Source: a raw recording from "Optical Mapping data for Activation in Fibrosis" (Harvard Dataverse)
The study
The collection maps electrical activation in paced atria from 7 goats, 3 controls and 4 with a history of persistent atrial fibrillation, each paced from four sites, so that activation can be compared between groups and sites.

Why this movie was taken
It is one recording of many, control animal G19008, paced from the 'left' electrode (appendage side; the label may not match the screen side). It shows the epicardium of the left atrial roof of an isolated, perfused heart, with voltage dye di-4-ANEPPS and blebbistatin to suppress contraction. Left panel: raw fluorescence. Right panel: same field, -dF/F against the first 40 ms, black -0.4% to white 4.0%, brighter = depolarised, Gaussian-smoothed (1.4 ms; 1 camera pixel). Field 17 x 17 mm, 85 µm per movie pixel. 500 frames, 2.00 ms each, a 1 s excerpt (7.096-8.096 s) of a 10 s recording. Protocol: S1 train every 500-600 ms, then one premature S2. Stimulus instants are not given; the authors' analysis windows from movie start are 24-204 ms (last S1 beat) and 254-404 ms (S2 beat); listed coupling 170 ms, unverified. Dim areas are noisy; drift and motion are uncorrected.

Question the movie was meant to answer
When, where and in what pattern does the tissue depolarise and recover around the last S1 and the S2 stimulus, and what follows?

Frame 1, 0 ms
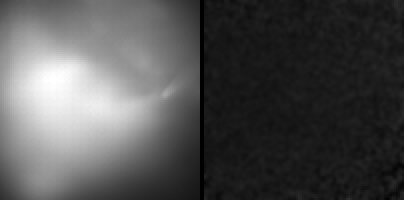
The system is the left atrial roof of a control goat, a thin sheet of atrial myocytes viewed from its epicardial surface and kept alive by perfusion. Each myocyte holds a negative resting potential, largely through inward-rectifier K⁺ current. A pacing stimulus opens Na⁺ channels in nearby cells, and current passing through gap junctions brings their neighbours to threshold, so depolarisation travels as a wave, typically faster along the fibres than across them. Ca²⁺ current then sustains the action potential until K⁺ currents repolarise the cell and Na⁺ channels recover from inactivation. Blebbistatin blocks myosin, largely uncoupling this electrical cycle from contraction, while di-4-ANEPPS in the membranes reports voltage.

The experiment follows one last regular S1 beat, then an early S2, listed at 170 ms. S2 tests whether cells have recovered enough to fire and conduct, or whether the wave slows, blocks or perhaps re-enters.

At present the atrium is probably in diastole, resting between beats: the voltage signal is uniformly near baseline, with no wavefront or recovering tail. Because baseline comes from these first 40 ms, this flatness is partly built in. The uneven raw fluorescence probably reflects dye loading, illumination and surface curvature rather than voltage, and the poorly lit margin is noisier.

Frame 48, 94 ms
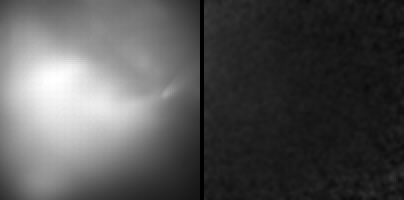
The roof myocytes stay at rest through at least 78 ms, and then the last S1 beat probably begins to reach them. By 94 ms the voltage signal has risen slightly along the edge nearest the most brightly fluorescing tissue and fades toward the opposite side, which is still at baseline. This smooth gradient stands out from the earlier flicker, so it fits depolarisation entering from that edge. The pacing site may lie beyond it, but no stimulus or focal origin is visible.

The rise is only a few tenths of a percent, so most of these cells have probably not yet fired. Current from depolarised neighbours brings a resting cell toward threshold only over about a millimetre, yet this faint signal spreads over several. Scattered light from tissue already active at or beyond the edge, or activation in deeper layers, probably contributes; a motion artefact is possible. A steep, advancing front would confirm the wave. The quiet period supports the earlier reading of diastole.

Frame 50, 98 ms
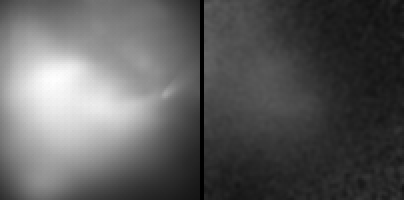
The last S1 beat is now depolarising the roof myocytes. Over 4 ms the voltage signal climbs from a few tenths of a percent to roughly 1% across a broad area, covering the brightly fluorescing tissue and reaching about 10 mm inward as a blunt tongue. The myocytes beyond its oblique leading border, and most of those in the dim margin, remain near baseline. This rapid, organised rise makes a motion artefact much less likely and fits Na⁺ current driving the upstroke.

The interior rises almost together with the edge, so simple entry from that edge, as I suggested earlier, now looks incomplete. A single surface wave would have to cover this distance at over 2 m/s, while atrial muscle usually conducts at around 1 m/s. Probably the wave travels in deeper bundles and surfaces over a wide area, or arrives broadside; light scatter and temporal smoothing exaggerate the simultaneity. The still-modest, graded signal suggests that the optical upstroke, averaged over depth, is incomplete.

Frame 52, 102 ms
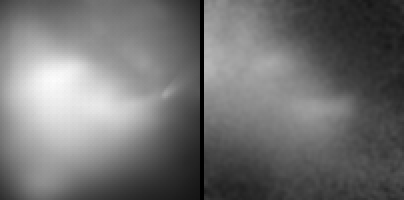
The S1 upstroke is now well under way across the brightly fluorescing roof. Voltage signal there rises nearly in step from about 1% through 1.6% to above 2% in 4 ms, so Na⁺ current is probably depolarising many myocytes almost together, consistent with the broad or deep arrival suggested earlier. Each optical pixel averages many cells through the depth of the wall, which stretches the rise over several milliseconds.

Spread is uneven. The depolarised tip advances along the bright ridge at an apparent 1.2–1.4 m/s, the fast end of what atrial muscle usually shows. Conduction along a fibre bundle would give this, although a wave surfacing from below would also inflate it. The oblique border sharpens but moves little, and the myocytes beyond it stay near baseline. It roughly parallels the raw-fluorescence boundary, so a change in fibre direction or thickness may delay the wave, or overlying tissue may hide it; later activation there would argue against lasting block. On the other flank, the signal grades down to tissue that is barely depolarised.

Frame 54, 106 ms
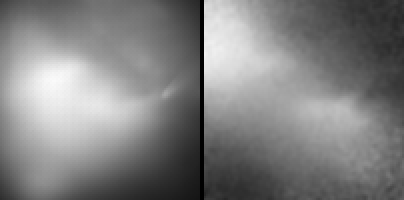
The S1 upstroke is finishing in some regions while others still climb. The mid-roof myocytes have nearly completed their rise at about 2.5% and gain only a few tenths of a percent. Those near the edge where the signal first appeared, on the side toward the oblique border, keep rising at an undiminished pace, from about 2.2% to 3.4%, and passed half their present height about 2 ms after the mid-roof did. The edge therefore showed the earliest faint signal, but most of its wall fires after the middle. This fits activation reaching the mid-roof first, probably from deeper fibres, then spreading outward; the early faint signal at the edge would be light from neighbouring or deeper active muscle. Local wall thickness and dye response also set the amplitude.

At the other end, the tongue strengthens and fans into the dim margin, where the signal climbs above its noise. Depolarisation is therefore probably passing beyond the ridge into adjoining myocytes rather than ending at its tip.

Beyond the oblique border, the tissue rises slightly, to roughly 1%. That hints at delayed activation rather than lasting block, but scattered light could contribute, and no steep front has crossed. The opposite flank, farthest from the border, remains the least depolarised part of the roof's near side.

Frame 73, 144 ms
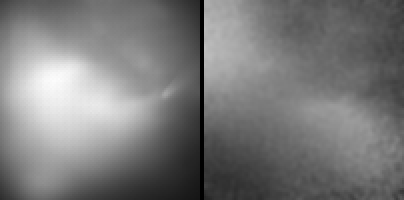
The roof myocytes complete their S1 upstroke and begin a gradual repolarisation. The strongest near-edge region peaks at about 3.6–3.8% near 108 ms, then falls to roughly 2.5% by 144 ms. The tongue also fades without travelling further, so decline is slower than the rise and occurs largely in place. This fits a triangular atrial action potential, in which K⁺ currents, probably including transient outward and ultrarapid components, outweigh Ca²⁺ current early. Uncorrected drift or residual motion could alter the apparent decay.

Beyond the oblique border, the signal climbs to about 1.6% by 112 ms and peaks near 1.7% at 116 ms, while the bright region beside it is already declining. Its half-rise comes about 7 ms after that of the mid-roof. Scatter alone explains that poorly, so these myocytes probably activated several milliseconds late, arguing against lasting block.

The opposite flank never develops a large upstroke. Its weak signal, about 0.6%, may therefore reflect poor optical response rather than simply late activation, as my earlier description suggested. Tissue remains above baseline across much of the roof, so repolarisation is incomplete.

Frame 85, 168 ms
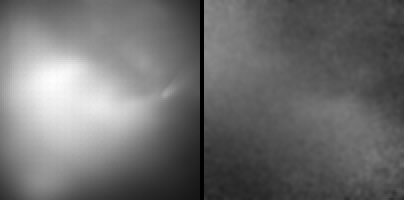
The roof myocytes continue repolarising after S1. Net outward K⁺ current is probably returning them toward rest as Ca²⁺ current wanes. In the strongly responding near-edge region, the voltage signal falls from about 2.5% to 1.8%, half its peak some 67 ms after its main upstroke. The tongue falls more modestly, from about 2.2% to 1.6%, so the regional contrast narrows. The tongue reached half-rise within about a millisecond of the near edge, so later activation explains little of this. Its cells may have longer action potentials, though different optical responses or drift could also contribute.

The decline occurs smoothly and largely in place, with no repolarisation front crossing the roof. This suggests that each region recovers on its own, similar clock after nearly synchronous activation. Tissue beyond the oblique border also fades, to just under 1%, consistent with its having fired rather than merely remaining at rest.

No new upstroke appears. Many myocytes are probably still refractory, because their Na⁺ channels recover only as the membrane approaches rest; the optical signal cannot show excitability directly.

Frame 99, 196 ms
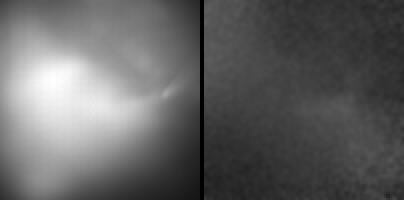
The roof myocytes are in the later part of S1 repolarisation. K⁺ efflux, with the inward rectifier probably taking a growing share as the membrane nears rest, is drawing them back toward diastolic potential. The voltage signal falls smoothly in the near-edge region from about 1.8% to 1.0%, under a third of its peak, and somewhat more slowly than over the previous interval.

The tongue drops only from about 1.6% to 1.0%, so it now matches the near-edge tissue despite its smaller peak. It retains a larger fraction of its own peak, and the two regions fired almost together. Half-recovery took about 74 ms from the upstroke in the tongue against 67 ms near the edge. Longer action potentials there are therefore more likely than late firing, though mixed layers, dye response or drift could still contribute. Tissue beyond the oblique border is closest to baseline, near 0.5%.

No new upstroke has appeared. Na⁺ channels are probably recovering from inactivation, perhaps unevenly, with the tongue lagging; how S2 conducts there would test this.

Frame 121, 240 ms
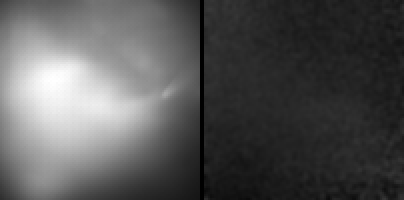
The roof myocytes have almost finished S1 repolarisation. The voltage signal in the near-edge tissue and tongue falls smoothly from about 1.0% to 0.35-0.4%, and tissue beyond the oblique border is close to baseline. The decline slows towards its end, as expected when the membrane nears the K⁺ equilibrium potential and the driving force for K⁺ efflux shrinks. Inward-rectifier current probably now holds most cells near rest.

The tongue stays faintly above its surroundings until about 232 ms, then nearly merges with them, so any recovery lag there is now small. The remaining few tenths of a percent, about a tenth of the peak, could be an unfinished tail or drift.

No new wavefront has appeared. If S2 does follow by 170 ms and conducts like S1, it should arrive around 265-275 ms, or later if slowed. By then most Na⁺ channels have probably recovered, although refractoriness can outlast repolarisation, so uniform voltage does not guarantee uniform excitability.

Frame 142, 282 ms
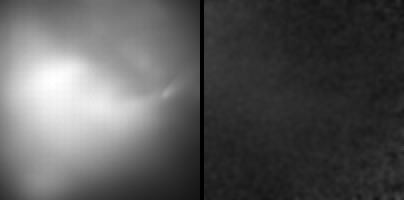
The roof myocytes come close to rest but probably not all the way before what is probably the S2 beat begins to reach them. The residual voltage signal sinks to about 0.25% by 254-260 ms and is still 0.15–0.25% over the bright roof at 274 ms, around 6% of the S1 peak. Because it is still declining, an unfinished repolarisation tail is likelier than steady drift, although drift cannot be excluded. The tongue no longer lags.

By 282 ms the signal has risen to roughly 0.4-0.5% along the same edge where S1 first appeared and over the mid-roof, both about 0.25% above their residual level. For S1 at 94 ms the middle was clearly behind the edge, so the two are more nearly level this time. A similar approach route is likely, with light scattered from deeper or neighbouring active muscle again contributing. A full upstroke has yet to confirm it.

The two faint onsets are about 188 ms apart. If the listed 170 ms coupling is right, S2 took roughly 18 ms longer to arrive, which would fit delayed capture or slower conduction through muscle whose Na⁺ channels have not fully recovered; the unverified coupling could also be wrong.

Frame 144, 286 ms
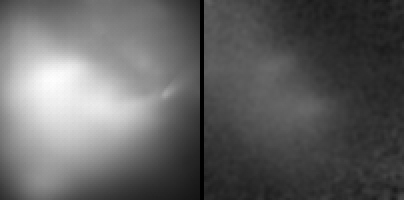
The S2 beat now depolarises the roof myocytes, so the premature stimulus has probably captured and conducted here. Within 4 ms the voltage signal climbs from about 0.4% to 1.0-1.3% over the brightly fluorescing tissue and some 10 mm inward. This organised rise fits recovered Na⁺ channels driving a new upstroke.

The pattern closely resembles S1 at 98 ms, again about 188 ms later. The interior rises with the near edge or slightly ahead, strongest in two patches beside the oblique border, so the edge entry suggested at 282 ms is again incomplete. The patches may be sites where deep activation reaches the surface, though local optical response could also favour them.

Myocytes beyond the border remain near baseline, suggesting delay again rather than yet proving block. The spread shows no obvious slowing within this field, so any extra S2 delay probably arose nearer the pacing site, although 2 ms sampling could miss small differences.

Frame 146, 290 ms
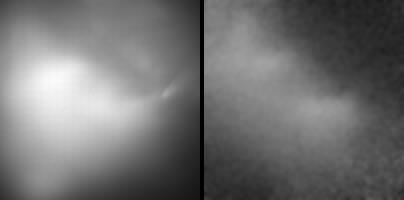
The S2 upstroke is now well under way, but the roof myocytes fire less briskly than they did for S1. Voltage signal in the two patches beside the oblique border climbs from about 1.2% to 2.2% in 4 ms, a gain of 1.0-1.1%, where S1 gained 1.4–1.6% by 102 ms; near the edge the gain is 0.85% against 1.2%. Na⁺ channels have therefore recovered enough to conduct, but probably not fully, as expected if cells fire before their repolarisation tail has ended. An optical upstroke averaged over depth is only a rough guide to Na⁺ current, and greater spread of activation times between layers would look similar.

The tongue's tip advances along the ridge at an apparent 1.1–1.4 m/s, close to its S1 speed. The tongue's slightly late S1 recovery has therefore left no obvious slowing of spread here.

The oblique border sharpens but stays in place, and the myocytes beyond it remain near baseline. Such a delay on both beats favours a fixed structural cause, such as fibre direction or thickness, over refractoriness created by S2 alone. Later activation there would still be needed to exclude block.

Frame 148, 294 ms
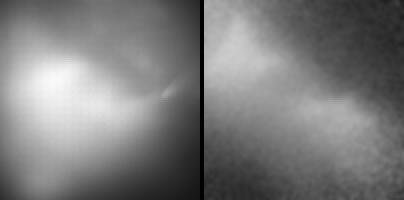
The S2 upstroke now separates the roof into early and late regions, much as S1 did at 106 ms. The mid-roof nears the end of its rise and gains only a few tenths of a percent, while near-edge myocytes beside the oblique border climb from about 1.9% to 2.7% in 4 ms, overtaking the patch that led them. The same order on both beats favours a fixed wall architecture, probably with activation surfacing under the mid-roof and reaching the near edge later.

The near-edge rise has held about 0.2% per ms since 288 ms, never reaching the 0.35% per ms of S1, and its signal is well below the 3.4% that S1 showed 188 ms earlier. S2 therefore has a slower, more drawn-out upstroke here. Incompletely recovered Na⁺ channels could produce it, as could layers firing one after another; a smaller action potential may add to it, and the coming peak will help separate these.

The tongue strengthens and fans into the dim margin, so the premature wave is probably conducting onward. Just beyond the oblique border, the signal also rises slightly, consistent with delayed activation, although scatter could contribute and no steep front has crossed.

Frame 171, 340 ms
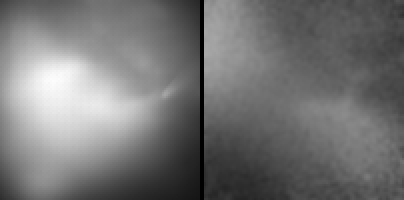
The S2 action potential peaks and the roof myocytes begin to repolarise, as K⁺ currents again overtake Ca²⁺ current. Near-edge tissue climbs from about 2.7% to 3.4% around 300 ms, then falls smoothly to roughly 2.2% by 340 ms, while the tongue fades in place. This peak is only about 5% below that of S1, so the deficit at 294 ms was mostly a slower, later upstroke, although the rise from its unrecovered starting level is some 13% smaller. Near-edge half-rise trails the mid-roof by nearly 4 ms, against 2 ms for S1.

Tissue beyond the oblique border rises from about 0.7% to 1.3% by 302 ms, peaks near 1.5% around 310 ms, then declines slowly. These myocytes therefore probably activated late again, making conduction block at this border unlikely on either beat. Their half-rise trails the mid-roof by about 9.4 ms, against 7.3 ms for S1, so the premature wave probably crosses more slowly, as less available Na⁺ current would predict.

The early decay resembles that of S1 at matched delay, so any shortening by prematurity, common in other atrial muscle, is not yet obvious; late repolarisation will test this better. The opposite flank stays weak, and no second wavefront or re-entry appears.

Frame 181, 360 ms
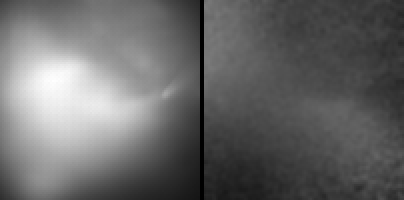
The roof myocytes move through mid-repolarisation of the S2 beat, with net outward K⁺ current probably drawing the membrane back toward rest as Ca²⁺ current wanes. The voltage signal in near-edge tissue falls smoothly from about 2.2% to 1.5%, less than half its peak roughly 60 ms after it, while the tongue falls from about 1.9% to 1.3%. Tissue beyond the oblique border declines to under 1%, as expected if it fired and is now recovering.

The fade again happens in place, and regional contrast narrows as it did after S1, which favours cells repolarising on similar local clocks over a travelling recovery front. Allowing for the 188 ms separation, near-edge tissue now sits about 0.1% below its S1 level, equivalent to running some 4 ms ahead, and the tongue is 0.1–0.2% below. Any shortening of the premature action potential is therefore small, and drift could account for part of it. No new upstroke or returning wave appears.

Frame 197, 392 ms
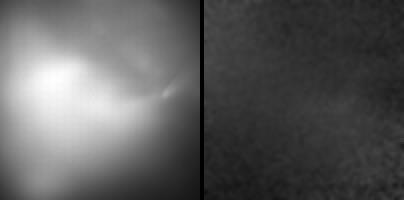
The roof myocytes are now in late repolarisation of the S2 beat, with inward-rectifier K⁺ current probably taking over as the membrane nears rest. The voltage signal in near-edge tissue falls smoothly from about 1.5% to 0.75%, and the tongue falls from about 1.3% to 0.7%, so the two nearly merge. Tissue beyond the oblique border drops to roughly 0.4%. The tongue again retains more of its own smaller peak, which supports a repeatable regional difference, probably in action potential duration.

Allowing for 188 ms, this moment matches about 204 ms in S1. Both regions lie 0.1–0.2% below the level expected there, and the near edge has done so since about 345 ms, so the premature action potential is probably a few milliseconds shorter. Slow drift of that size cannot be excluded.

Recovery remains smooth and in place, and no returning wave or new upstroke appears. As excitability probably recovers, continued quiet would argue against S2 having triggered re-entry.

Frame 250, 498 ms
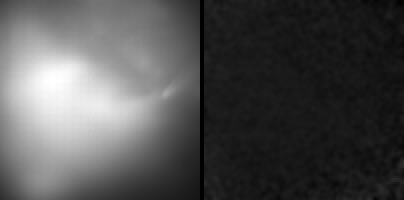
The roof myocytes complete S2 repolarisation and return to rest, with inward-rectifier K⁺ current now probably holding the membrane near its resting potential. The voltage signal in near-edge tissue falls smoothly from about 0.75% to 0.3% by 428 ms, then creeps to 0.1% or less by 480-498 ms; the last tenth of a percent could be drift. The tongue stays faintly above its surroundings until about 410-428 ms before merging with them, repeating its slight lag after S1.

Near-edge tissue recovers by 80% about 107 ms after its upstroke, against 111 ms for S1, and the tongue in about 113 ms against 120 ms. The premature action potential therefore looks a few percent shorter, a small effect that slow drift could partly produce. The tail that remained when S2 arrived is gone now that no beat interrupts it.

No upstroke interrupts this decline. The near edge fell below a tenth of its peak some 70 ms ago, when many cells were probably becoming excitable again, so a re-entrant wave returning through this field becomes less likely. Activity confined elsewhere in the atria cannot be excluded.

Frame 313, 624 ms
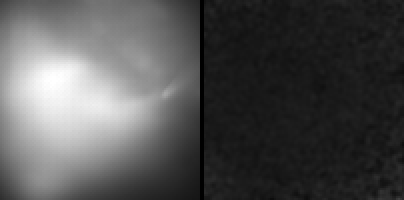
The roof myocytes stay at rest throughout this interval, with inward-rectifier K⁺ current probably holding them near resting potential. Voltage signal remains at baseline in the near-edge tissue, the tongue and beyond the oblique border, and the flicker in the dim margin forms no front that spreads or persists.

The quiet now lasts roughly 200 ms after near-complete S2 recovery, slightly longer than the 188 ms between the two beats. Most cells should be excitable by now, so a wave re-entering this field would probably have shown itself; S2 therefore most likely produced a single conducted response here, although a circuit confined elsewhere that fails to invade the roof remains possible. The steady baseline also suggests that the last few tenths of a percent at 428-498 ms were more likely the end of repolarisation than ongoing drift. No spontaneous beat or further paced beat reaches the roof yet.

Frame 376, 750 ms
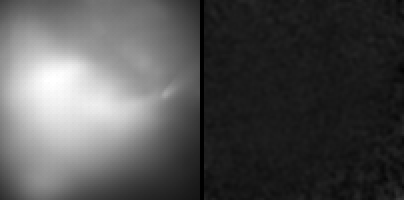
The roof myocytes remain at rest, with inward-rectifier K⁺ current probably still clamping them near resting potential. The voltage signal stays at baseline in the near-edge tissue, the tongue and beyond the oblique border, and only noise flickers in the dim margin. A beat like S1 or S2 keeps this tissue visibly depolarised for over 100 ms, so it could hardly have passed unnoticed.

The quiet has now lasted some 320 ms since near-complete S2 recovery, well beyond the time a circuit repeatedly exciting this field would be expected to take. This strengthens the view that S2 gave a single conducted response here, without sustained re-entry. Nor has a sinus beat arrived, about 460 ms after the S2 upstroke. In other hearts, a premature atrial beat can enter and reset the sinus node, delaying its next discharge; that may contribute here, but the node is outside this view.

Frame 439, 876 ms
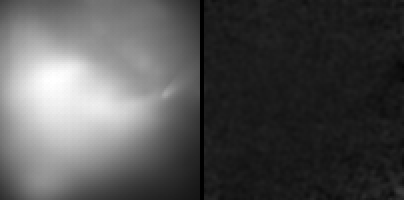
The roof myocytes remain at rest, with no visible change: the voltage signal stays at baseline in the near-edge tissue, the tongue and beyond the oblique border, and the flicker in the dim margin never organises into a front.

This quiet now says something about the pacing. Had the S1 train simply continued at its 500-600 ms interval, a beat should have reached the roof around 600-700 ms. Even a train restarted from S2 at the shorter interval should have arrived near 790 ms. Stimulation has therefore probably paused after S2, although a 600 ms restart would not be due until about 890 ms, and failed capture cannot be excluded.

No intrinsic beat has arrived almost 590 ms after the S2 upstroke, and no slow depolarisation precedes one. These myocytes show no sign of automaticity or an afterdepolarisation large enough to detect, as expected if inward-rectifier K⁺ current holds them stably at rest.

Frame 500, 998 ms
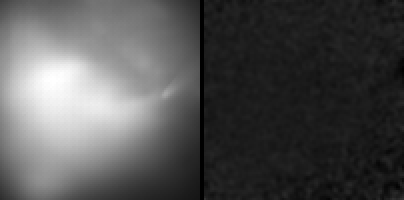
The roof myocytes stay at rest to the end of the excerpt, with voltage signal at baseline in the near-edge tissue, the tongue and beyond the oblique border, and only noise in the dim margin. A train restarted 600 ms after S2 should have reached the roof by about 890 ms, so a pause in stimulation is now the simplest reading, although failed capture remains possible. In another control (G19009) paced from this site, the next beat after S2 crossed the roof with a different sequence about 550 ms later, which fits an intrinsic beat after pacing had stopped there too.

No intrinsic beat has arrived here some 710 ms after the S2 upstroke. Pacing can suppress the sinus node in other hearts, and that or a slow isolated node may explain the silence.

Overall, this control roof conducted both S1 and S2 with nearly the same sequence and similar in-place recovery, but prematurity left a mark. The S2 upstroke rose at roughly three quarters of the S1 rate, and activation beyond the oblique border and near the edge came about 2 ms later relative to the mid-roof. Incompletely recovered Na⁺ channels are the likely cause. Any further S2 delay probably arose closer to the electrode. S2 produced no visible re-entry here, though one trial at one coupling interval cannot establish that this atrium resists it.

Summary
The left atrial roof is a sheet of gap-junction-coupled myocytes. Na⁺ current probably drives each upstroke, Ca²⁺ current briefly sustains it, and K⁺ currents restore rest. Voltage dye shows the tissue quiet until about 88 ms. The last S1 beat appears faintly by 94 ms at the edge near the oblique border, then rises across some 10 mm by 98 ms. The mid-roof passes half-rise first, near 99 ms; the near edge and the tongue along the bright ridge follow about 2–3 ms later, and tissue beyond the oblique border about 7 ms later. Near-edge tissue peaks at 3.6–3.8% near 108 ms. Recovery is smooth and largely in place, about 90% complete by 240 ms, with a residual 0.15–0.25% still present when S2 arrives.

S2 appears at 282 ms, about 188 ms after S1, and repeats the sequence with a slower upstroke: a broad rise at 286 ms, tongue extension at 290 ms and a near-edge peak of about 3.4% near 300 ms. Recovery is nearly complete by 428 ms and at rest by 480–498 ms. No further activation reaches the roof through 998 ms.

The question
The movie answers this partly. Timing and outcome are clear: S1 activates the roof at 94–116 ms and S2 at 282–310 ms, each is about 90% recovered within roughly 130–155 ms, and no re-entry or extra beat follows in this field (428–998 ms). Both beats share one pattern: a broad early rise led by the mid-roof, a tongue along the ridge and a delay beyond the oblique border. Prematurity slows the upstroke to roughly three quarters of its S1 rate, adds about 2 ms to the delay near the edge and beyond the border, and probably shortens the action potential by a few milliseconds. The entry route and true conduction velocity remain unclear, because sampling is 2 ms and the signal averages over depth. Without stimulus times, the excess of the 188 ms interval over the listed 170 ms cannot be assigned to slowed conduction. No comparison between groups or pacing sites is possible.

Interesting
1. The faintest early signal appears at the near edge, yet the mid-roof completes its upstroke first on both beats and activation spreads outward from it, even back toward that edge. Deep bundles may surface under the mid-roof; breakthrough from endocardial to epicardial layers is recorded in human atria (PMC7047215). A broadside wave or light scatter could contribute. Confidence: high for the order, low for the cause. Test: simultaneous endocardial and epicardial mapping with faster sampling.

2. The oblique border delays the wave on both beats and follows a raw-fluorescence boundary, and S2 lengthens the delay from about 7.3 to 9.4 ms while slowing the upstroke across the roof. A fixed change in fibre direction or thickness, combined with incompletely recovered Na⁺ channels, could explain both; overlying tissue could also mask the signal. In another control (G19009), S2 arriving after 179 ms showed neither slowing nor added spread, so coupling alone does not dictate it. Confidence: high that the delay repeats, moderate that S2 slows it, low for the structural cause. Test: contact electrodes across the border, pacing from its other side at graded couplings, then histology.

3. The tongue retains more of its smaller peak during recovery after both beats, though it fires almost together with the near edge. Half-recovery takes about 74 against 67 ms after S1 and 69 against 65 ms after S2. Its cells may have longer action potentials, but mixed layers, drift or scatter could contribute. Confidence: moderate for the difference, low for the cause. Test: microelectrode or monophasic recordings in both regions.

